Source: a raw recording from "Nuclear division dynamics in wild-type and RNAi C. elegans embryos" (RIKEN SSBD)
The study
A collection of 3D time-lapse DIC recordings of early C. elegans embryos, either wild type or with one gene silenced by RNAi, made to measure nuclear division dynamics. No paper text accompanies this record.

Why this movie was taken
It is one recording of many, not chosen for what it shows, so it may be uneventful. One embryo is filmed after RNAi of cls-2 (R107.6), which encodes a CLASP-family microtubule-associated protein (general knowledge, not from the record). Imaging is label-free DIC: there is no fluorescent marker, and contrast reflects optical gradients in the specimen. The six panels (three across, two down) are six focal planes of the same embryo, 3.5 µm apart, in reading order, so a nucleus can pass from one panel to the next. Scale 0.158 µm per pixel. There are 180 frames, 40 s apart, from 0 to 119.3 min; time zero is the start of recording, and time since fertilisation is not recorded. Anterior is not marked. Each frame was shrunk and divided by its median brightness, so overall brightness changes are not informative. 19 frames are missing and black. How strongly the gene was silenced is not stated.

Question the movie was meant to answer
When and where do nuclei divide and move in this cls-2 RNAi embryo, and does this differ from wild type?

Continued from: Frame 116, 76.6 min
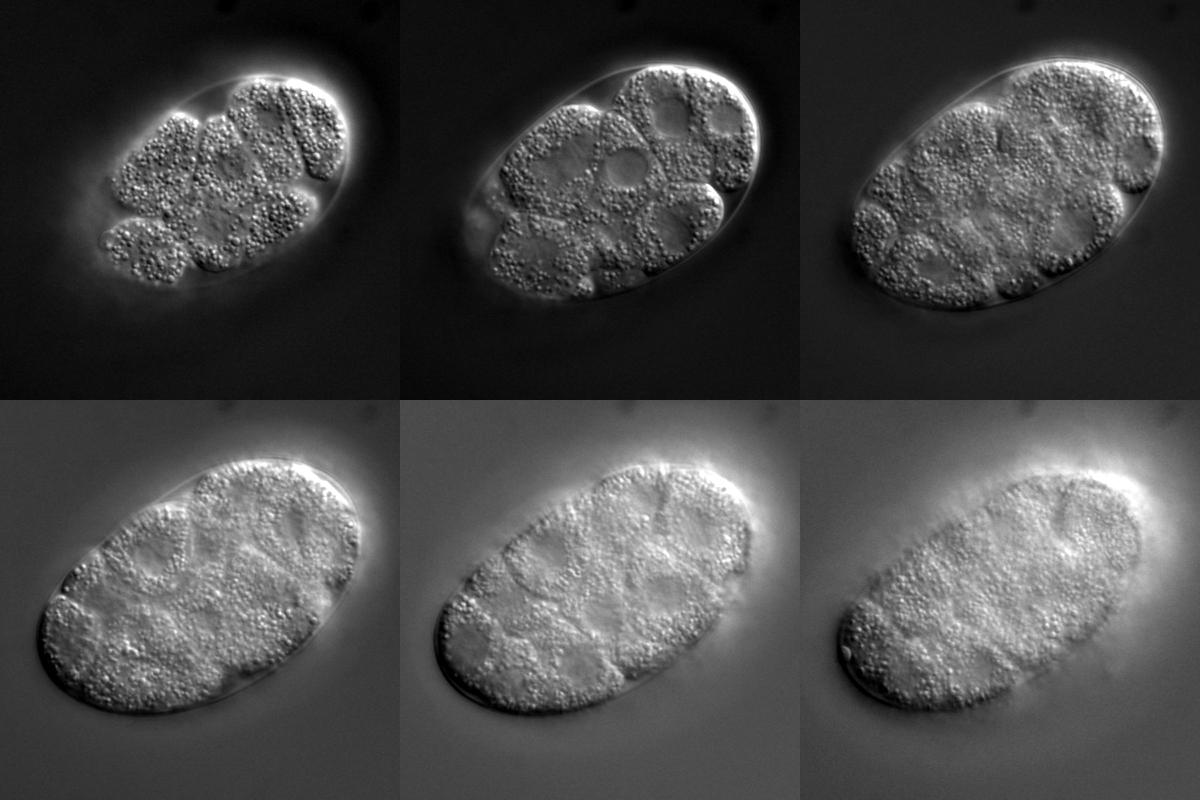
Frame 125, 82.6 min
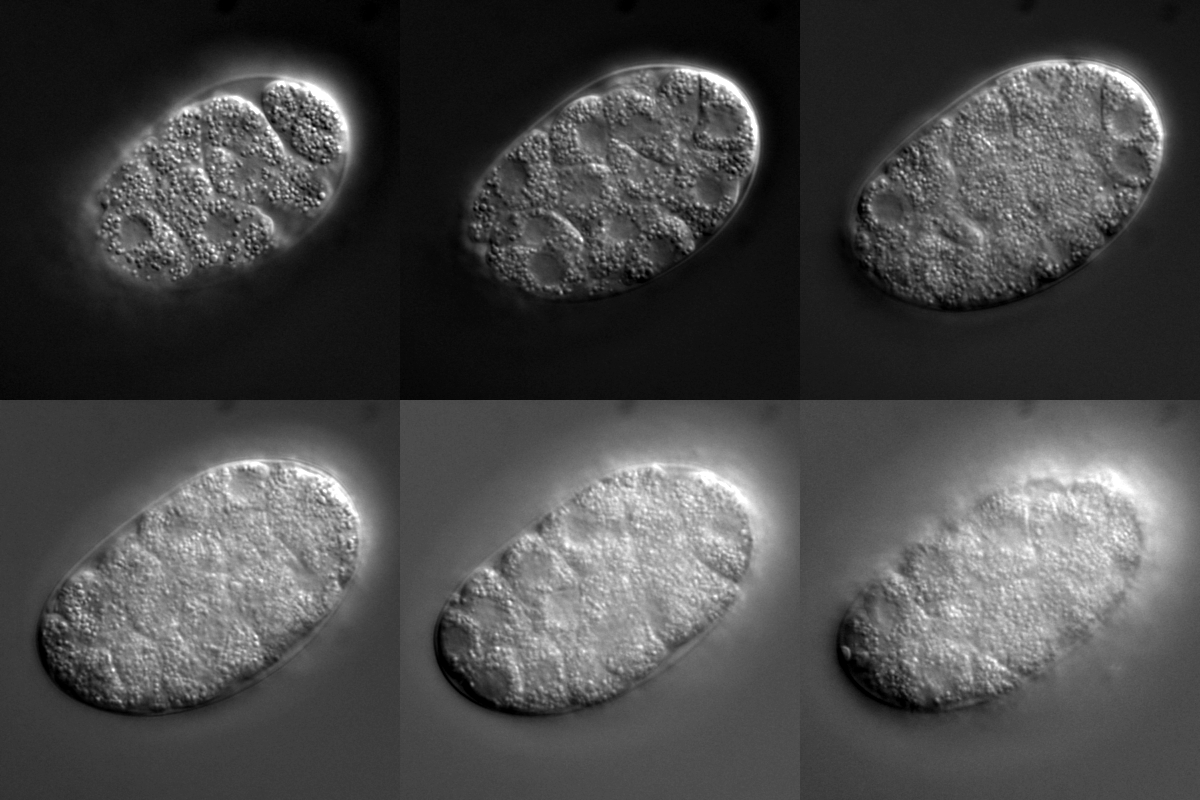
The AB descendants finish much of this mitotic round, and the C daughters enter theirs. The dorsal-anterior cell still holds its elongated spindle zone at 77.3 min, but by 80.0 min boundaries and small smooth discs occupy its territory, fitting cytokinesis and envelope reassembly.

The two presumed C daughters, one central and one dorsal-posterior, keep discs until 80.7 min. By 81.3 min neither disc is recognisable, and only diffuse clear zones remain, so they probably broke down their envelopes almost together. This is about 20 minutes after C's cleavage and a few minutes behind the AB cells. Their furrows are not resolved by 82.6 min.

Two closely apposed nuclei appear at the ventral-anterior end by 80.0 min and enlarge. They are probably in neighbouring or sister cells, since a curved border emerges beside them, but I cannot trace it fully, so one binucleate cell is not excluded.

The deep anterior and dorsal clefts close as daughters spread, probably through falling cortical tension and adhesion. At the posterior end, two small discs persist, consistent with P4 and D staying in interphase while AB and C divide. The embryo is probably nearing 24 cells, without obvious micronuclei.

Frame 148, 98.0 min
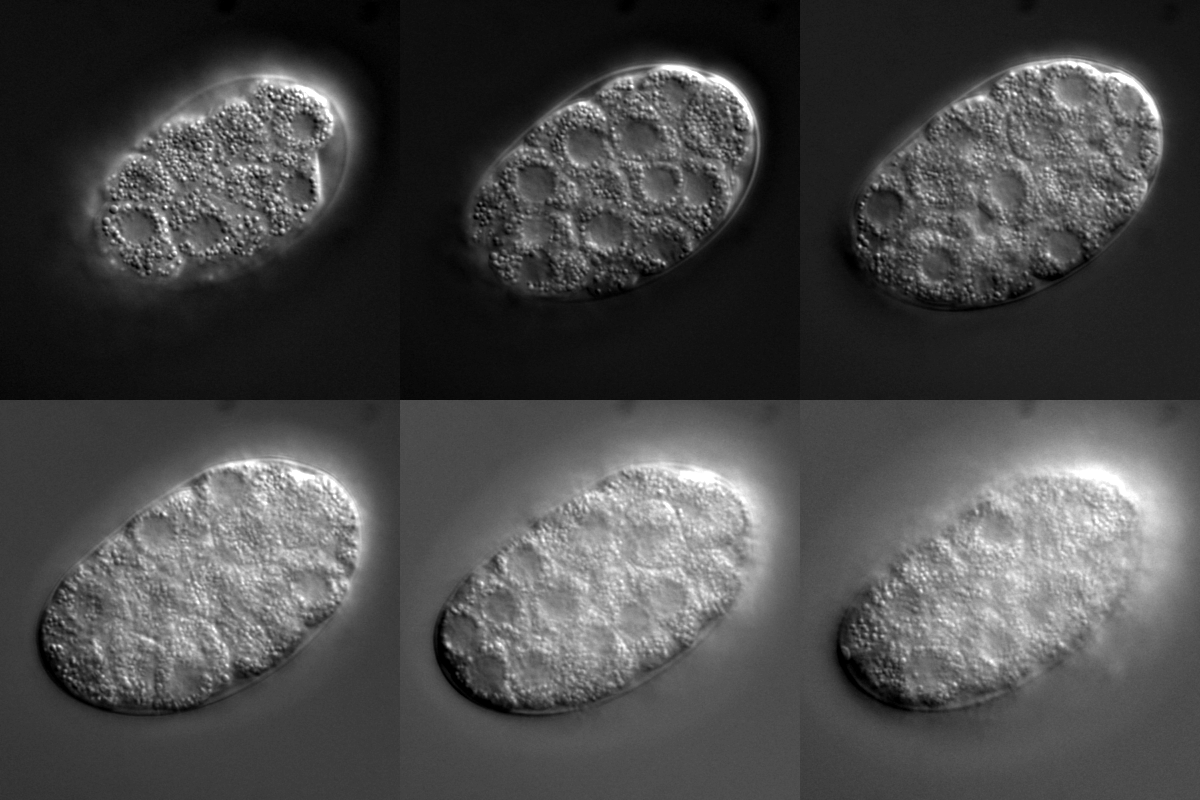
The AB descendants spend this interval mainly in interphase, enlarging their nuclei for the next round. Several small discs present at 82.6 min become large and crisp by 90–95 min, as expected from nuclear import and DNA replication. Small discs also return to the presumed C daughters' territory by about 85 min, fitting completion of their mitosis. Most AB nuclei remain intact at 98.0 min, over 20 minutes after the previous AB envelope losses began, which fits continued cell-cycle lengthening. One shallow disc in the formerly paired nuclei blurs by 98.0 min, but tilt could explain this as well as mitotic entry.

At the presumed posterior end, two cells round up and retract from the shell by 90.6 min, leaving a cleft and then a persistent gap. The small disc that appears in one lobe lies where a presumed D nucleus sat one plane deeper until about 88 min. It has therefore more probably risen with its cell than re-formed after division, since I see no spindle or furrow there.

A disc becomes clear in the embryo's interior by about 95 min. This timing would suit E-cell ingression at gastrulation, driven by apical actomyosin, but its identity is uncertain. No extra nuclei are obvious.

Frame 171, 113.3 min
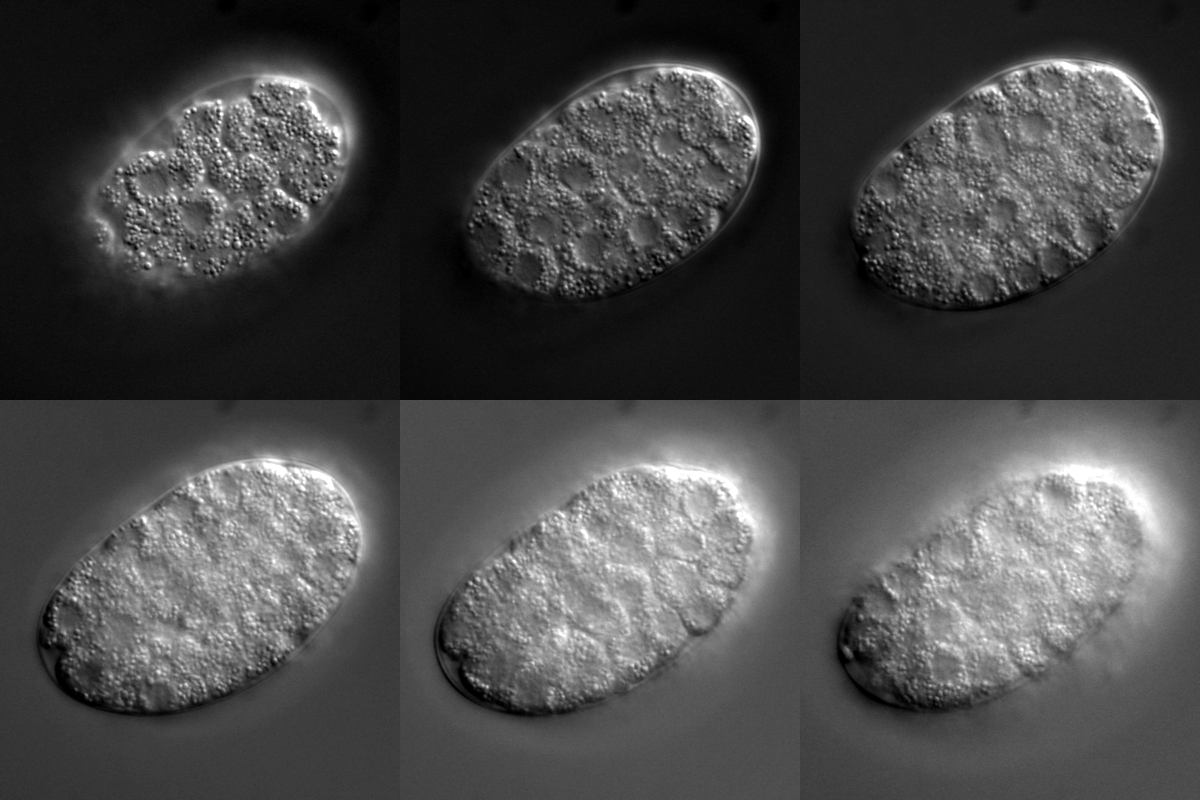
The AB descendants have gone through another mitotic round, roughly doubling their nuclei. Most large discs persist at 100.6 min, but many are gone or diffuse by 103.3–105.3, consistent with envelope breakdown. A few last longer, so synchrony is loosening. At about 105–108 min the shallow cells round up and clefts deepen between them, probably through rising cortical tension and cytokinesis. By 113.3 min many smaller, crisp discs fill the shallower planes, as expected from nuclear reassembly in smaller daughters.

Envelope loss comes about 25–28 minutes after the previous round, continuing the normal lengthening of the AB cycle. The embryo probably now holds over 40 cells, though not all are resolved.

Inside the embryo, sharp curved borders enclose a broad granule-poor area from about 108 min, perhaps dividing or internalised cells; an E identity remains a guess. Deeper cells also withdraw from the shell at one end. No obvious extra nuclei suggest repeated missegregation, but small chromosome errors remain undetectable.

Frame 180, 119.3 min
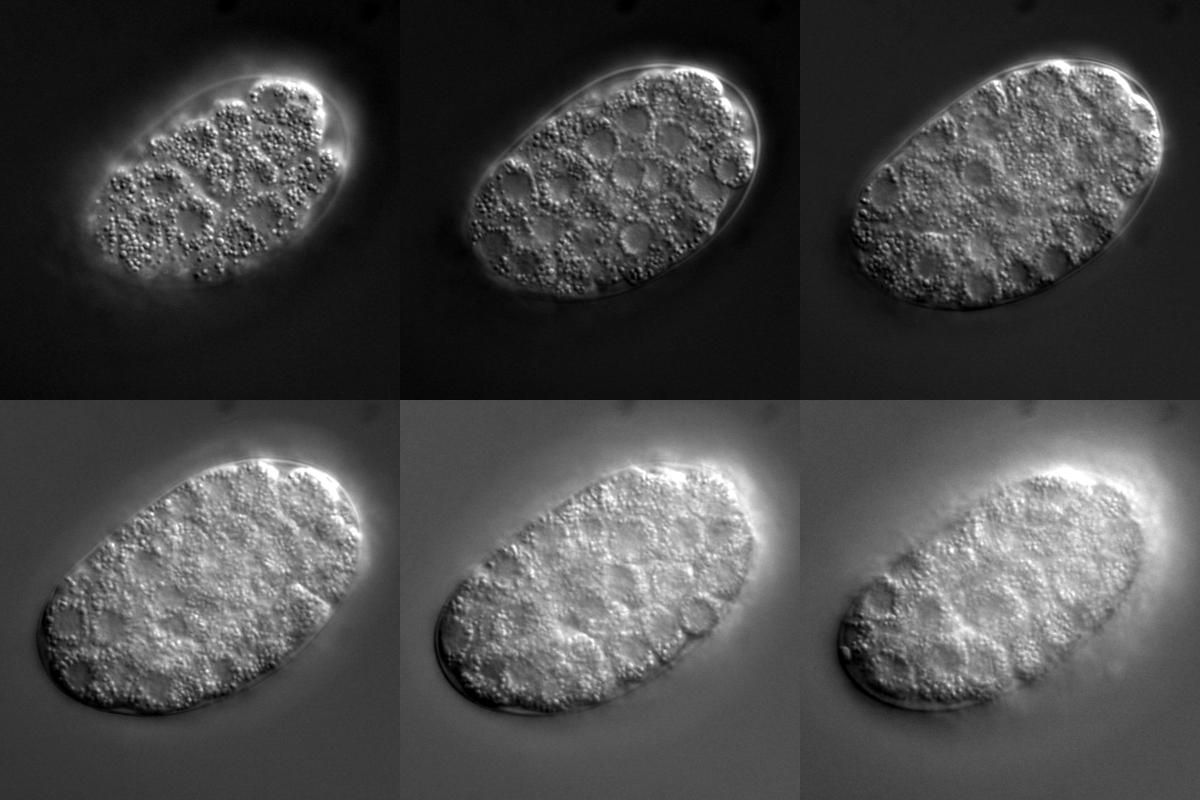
The AB descendants are back in interphase, enlarging the nuclei rebuilt after their last division. Discs in the second plane become rounder and sharper from about 116 min and remain intact at 119.3 min, as expected from nuclear import and chromatin decondensation. No new mitotic round has clearly begun.

At one end, shallow cells retract from the shell by 114.6 min and the gap persists, with one small rounded cell holding a crisp nucleus. Probably cortical tension or inward movement of neighbours pulls them away, though I see no furrow there. Inside the embryo, smaller discs with clearer borders now occupy the earlier broad granule-poor area, suggesting that internal cells had divided and are re-forming nuclei; their lineage remains unknown.

Across the recording, division order and cycle lengthening resemble wild type. The exceptions are the near-equal first cleavage and the short AB–P1 lag, which probably belong together. Partial silencing or CLASP redundancy could explain the otherwise normal course; knockdown strength and subtle chromosome errors remain untested.

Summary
The embryo converts one zygote into lineages with different cell-cycle clocks, using microtubules to position nuclei and spindles and actomyosin to cleave and rearrange cells. The pronuclei met near the presumed posterior (0 min), centred by 2.7 min, and the zygote divided by 8–10 min into two cells of nearly equal size. AB and P1 divided at 22.7–24.0 min, almost together, and AB's skew gave the four-cell rhomboid, with rebuilt nuclei by 29.3 min. AB daughters cleaved around 38–39 min, EMS at 39.3 min and P2 from 42.7 min, giving eight cells by 46.7 min. The AB granddaughters furrowed at 55.3–57.3 min, C and probably MS and E by about 62 min, and P3 by 66.0 min. Later AB rounds ran at roughly 76–82 and 103–110 min, with the presumed C daughters entering mitosis at about 81 min, leaving probably more than 40 cells. Nuclei repeatedly reassembled, swelled, moved and lost their envelopes. In wild type, PAR polarity unequally distributes cell-cycle regulators and cell volume, producing this kind of lineage-specific timing. Cell names are inferred from position.

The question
Partly. The movie times the early divisions well: pronuclear meeting (0 min), first division (8–10 min), four-cell order (22.7–24.0 min), and the AB, EMS, P2 sequence (36.0–46.7 min). After about 62 min, overlapping cells and missing frames make identities and times less certain. Division order, placement and cycle lengthening resemble wild type, with two differences from wild-type embryos in the same collection. The first cleavage is nearly equal: AB takes about 50% of the area summed over six planes, against 57–59% in two wild types. P1 also furrows less than 80 s after AB, against roughly 2–2.7 min in three wild types. A second cls-2 RNAi embryo shows neither difference (about 58% over its middle planes, about 2.7 min), so this movie cannot attribute them to CLS-2 loss; recording dates differ, temperature is not given, and knockdown is unmeasured. Single nuclei at 29.3, 46.7 and 62.0 min argue against gross missegregation, but DIC cannot exclude chromosome errors or weak silencing. In the second embryo a small extra disc appears beside the P1 nucleus at about 17 min, so DIC can sometimes reveal possible extra nuclei.

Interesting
1. AB and P1 are nearly equal and divide almost together. In other work, AB–P1 asynchrony falls as their sizes converge, and embryos with AB at 48–53% of the mid-plane have variable survival (PMC7972452). Weak posterior spindle displacement would explain both features here. The pronuclei also centred slightly past the middle, at about 45–47% of embryo length from the anterior, which may have contributed. Confidence is good that the differences exist in this embryo, low that cls-2 caused them. Measure AB size, spindle position and envelope breakdown in many control and cls-2 RNAi embryos carrying histone, centrosome and membrane markers.

2. The P1 and P2 nuclei re-formed near the posterior end (15.3 and 29.3 min), then moved inward, about 8 µm in P1. This probably reflects posterior spindle pulling followed by dynein-driven centring. The wild-type recordings also show an off-centre P1 nucleus, so this is not evidence of a cls-2 effect. Track centrosomes and compare partial *gpr-1/2* or dynein depletion.

3. Small granular lobes appeared at the first cleft (15.3 min) and along the ventral-anterior margin (46.7 min), the latter no longer distinct by 50.0 min. They may be blebs from cortical tension or weak membrane attachment; cell fragments or compression effects are alternatives. CLS-2 limits cortical membrane ingression in oocytes (PMC7571700), but nothing here ties the lobes to its loss. Confidence is moderate that they exist, low on cause. Image membrane and myosin markers in uncompressed controls.

